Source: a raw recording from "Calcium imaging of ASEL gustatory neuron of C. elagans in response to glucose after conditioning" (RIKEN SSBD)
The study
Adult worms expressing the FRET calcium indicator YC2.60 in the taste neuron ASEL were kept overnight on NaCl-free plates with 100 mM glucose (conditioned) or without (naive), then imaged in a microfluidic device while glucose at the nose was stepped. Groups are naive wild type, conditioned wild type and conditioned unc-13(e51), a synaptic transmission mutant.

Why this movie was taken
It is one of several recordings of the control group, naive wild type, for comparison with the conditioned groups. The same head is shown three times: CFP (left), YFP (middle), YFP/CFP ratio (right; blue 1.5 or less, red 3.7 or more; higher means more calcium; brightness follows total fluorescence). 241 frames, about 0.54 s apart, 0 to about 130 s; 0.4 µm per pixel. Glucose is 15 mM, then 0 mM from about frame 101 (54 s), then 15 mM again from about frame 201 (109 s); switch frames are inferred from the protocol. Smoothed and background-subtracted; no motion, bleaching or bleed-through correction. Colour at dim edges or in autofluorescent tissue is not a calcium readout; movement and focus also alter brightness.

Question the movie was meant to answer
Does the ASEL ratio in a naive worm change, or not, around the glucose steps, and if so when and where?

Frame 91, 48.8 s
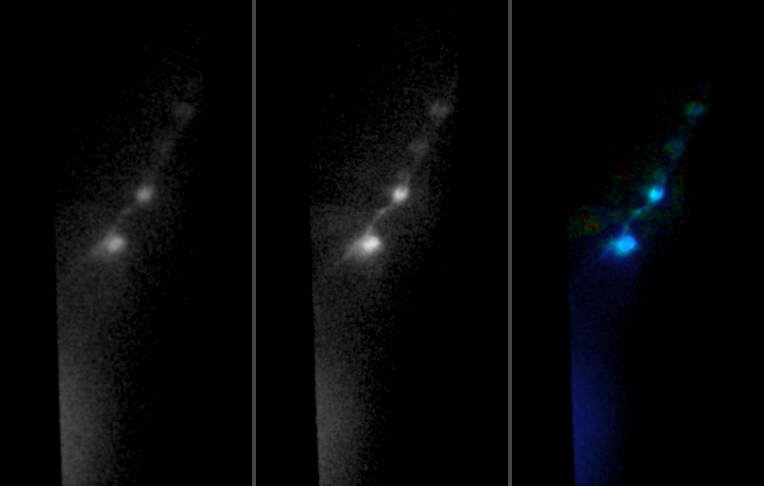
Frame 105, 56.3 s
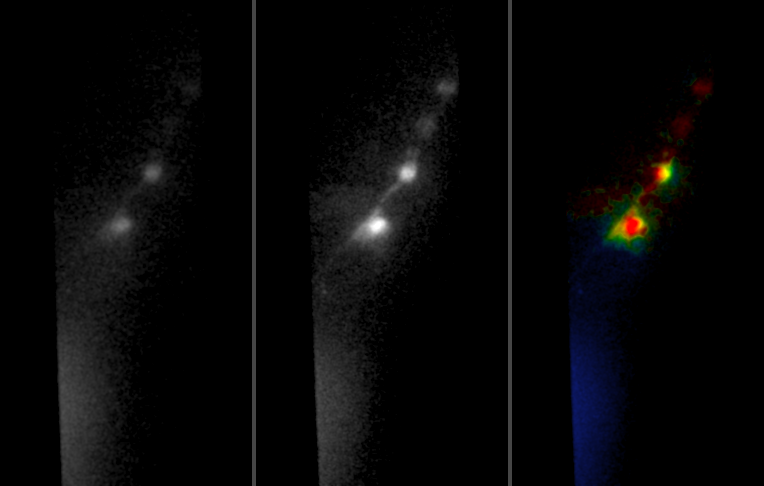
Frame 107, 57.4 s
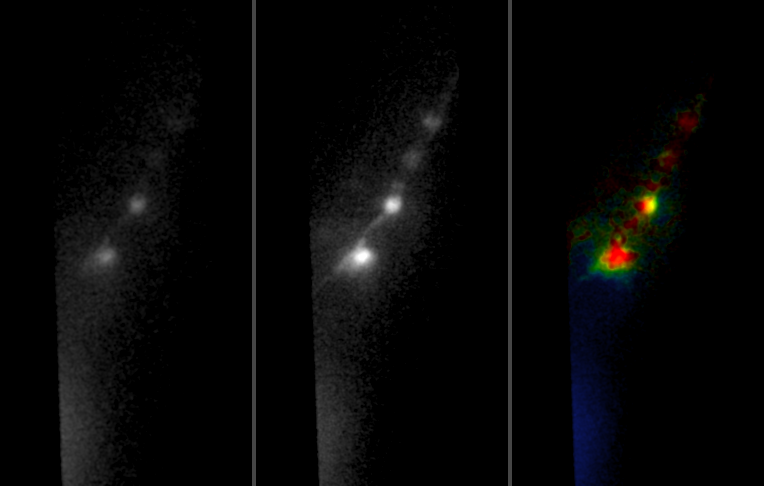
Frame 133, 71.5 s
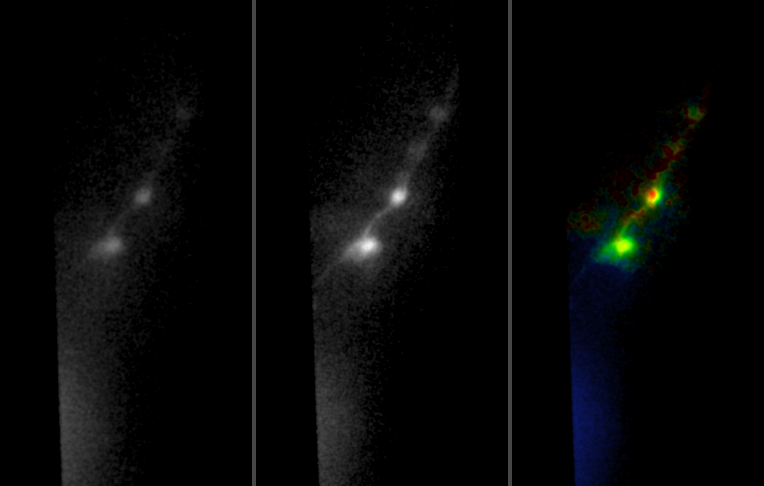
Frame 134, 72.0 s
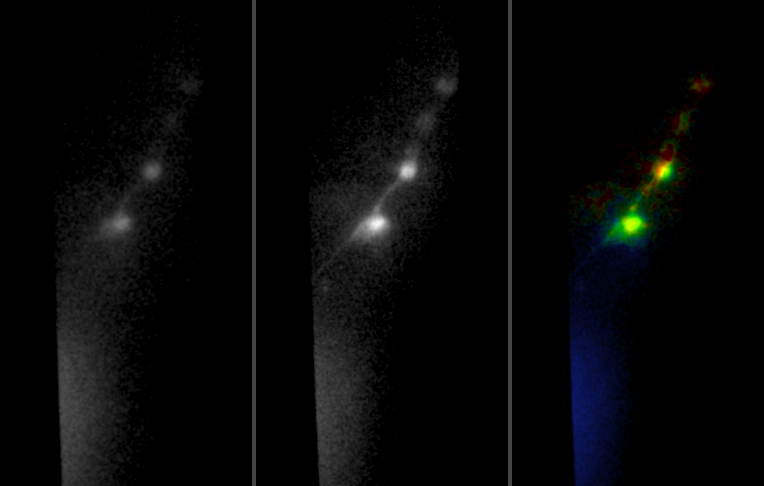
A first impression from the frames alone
ASEL is strongly excited by the inferred removal of glucose, opposite in sign to its salt response. The frames show the soma ratio leaping from about 2.2 to the top of the scale (about 3.7) within about 2 s, starting at the first time point after the inferred switch. YFP brightens, CFP dims by about a third, and the head is nearly still. From other work, ASEL is known for excitation by NaCl up-steps, so a large response to a glucose down-step in a naive worm is unexpected. It could be a direct glucose 'off' response, release from inhibition, or input from another neuron. Flow, osmotic or ionic changes at the switch remain possible.

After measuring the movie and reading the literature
Taste neuron fires when glucose is removed
In four of four untrained worms examined, a taste neuron best known for responding to rising salt became active within about a second of the expected removal of glucose, a real response that the authors' own paper already reports.

What these movies cannot test comes first: there is no glucose-to-glucose switch, no tracer and no ASER or unc-13 recording to open, so they show a calcium rise locked to the inferred switch, and the cause rests on the paper.

ASEL, the left member of the main salt-tasting pair, is classically excited by rising salt. In this naive worm it is excited when glucose is expected to fall. The soma YFP/CFP ratio is 1.95 ± 0.09 in the ten frames before the inferred switch, 2.17 at frame 101, 3.69 at frame 105 and 3.79 at its peak. YFP rises by a quarter while CFP falls by a third, as calcium FRET should. The head is still in frames 102-105 and shifts only afterwards. A small ramp over frames 95-101 precedes the jump and overlaps a movement; I draw nothing from it.

Could processing have produced this? Each frame was aligned, smoothed and background-subtracted, but the rise survives without tracking and with a local background (1.96 to 3.60; 2.00 to 3.83). Autofluorescent tissue does not rise; in the naive movies it falls by about 1-8%, the wrong direction and far too small.

The rise occurs in 4 of 4 naive worms opened, starting at frame 102 or 103, as the largest step in each movie. It occurs in 1 of 2 conditioned worms: WT_5 rises but has an equal step later, and WT_4 shows no step at the switch. Spontaneous steps are real, and in WT_10 one is nearly as large as its switch response. I therefore limit the claim to the four naive worms; two conditioned animals say nothing about their group.

The best explanation is a glucose OFF response. PMC10503759, which matches this record in protocol, groups and figure label, states that ASEL activity increases when glucose decreases and that ASER does not respond; by caption, Fig 2C and 2D plot this for 14 naive worms. Its buffer was set to 350 mOsm with glycerol, and conditioned unc-13 mutants respond like wild type, arguing against osmotic and synaptic rivals. Neuropeptide input, and a flow or glycerol effect, are not strictly excluded.

The 'opposite in sign to salt' part is a comparison across experiments: no salt step was given here, and the paper notes little or no Na+ response in ASEL of animals grown without NaCl. The salt ON response is confirmed independently in PMC6401061, and the paper itself draws the contrast.

The observation is real and its reading holds within those limits. It is the published result, so nothing of substance is left as new.

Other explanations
Motion, focus, tracking, lamp or processing artefact: against, reciprocal change, head still over frames 102-105, same result without tracking and with local background subtraction, autofluorescence falling if anything. WT_10's tracker did hop between two parts of the neuron at frames 98-102, but its frames and the tracking-free measure show the same rise. <0.02.
Spontaneous event: real and large in WT_10, WT_12 and WT_4, so one worm alone would be weaker evidence; 4 of 4 alignment argues against it. <0.02.
Osmotic step: Methods set 350 mOsm with glycerol. ~0.02.
Flow, pressure or glycerol change at the switch: reported lack of ASER response argues against a general effect, but no glucose-to-glucose control was found in the passages read. ~0.05.
Input from another neuron: reported unc-13 result argues against synaptic input, in conditioned worms only; neuropeptides remain open. ~0.1, as a route within the OFF response and not an alternative to it.

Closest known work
PMC10503759 (opened): same neuron, indicator, protocol and sign; almost certainly the source. Left as new: nothing of substance, only single-worm frame-level timing and checks. PMC6401061 (opened): ASEL depolarises all-or-none to NaCl up-steps, ASER to down-steps; same cell, opposite sign, different stimulus. PMC8429449 and PMC6333676 (not opened, seen in searches 11, 14, 15): ASE salt responses.

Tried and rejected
Rejected as causes: motion, tracking, background, lamp change, ROI size, saturation, repeated frames.
Measurements against, or weaker than first stated: the autofluorescence ratio is not flat everywhere. It falls about 3-5% in WT_10 and WT_12 and about 8% in WT_2, whose strip is very dim (0.904 to 0.828), and about 1% here. This is opposite in sign and far smaller than the neuronal rise of about 50-100%; its cause is unknown. WT_4 shows no switch response; WT_5's is not unique in its trace. Spontaneous steps occur. Ramp over frames 95-101: confounded with movement and uncertain switch timing, not read as anticipation. Soma-versus-spot order: dropped. A uniform-chance figure for 4 of 4 alignment (3e-7) is not relied on, because the switch time was known and the traces are autocorrelated.

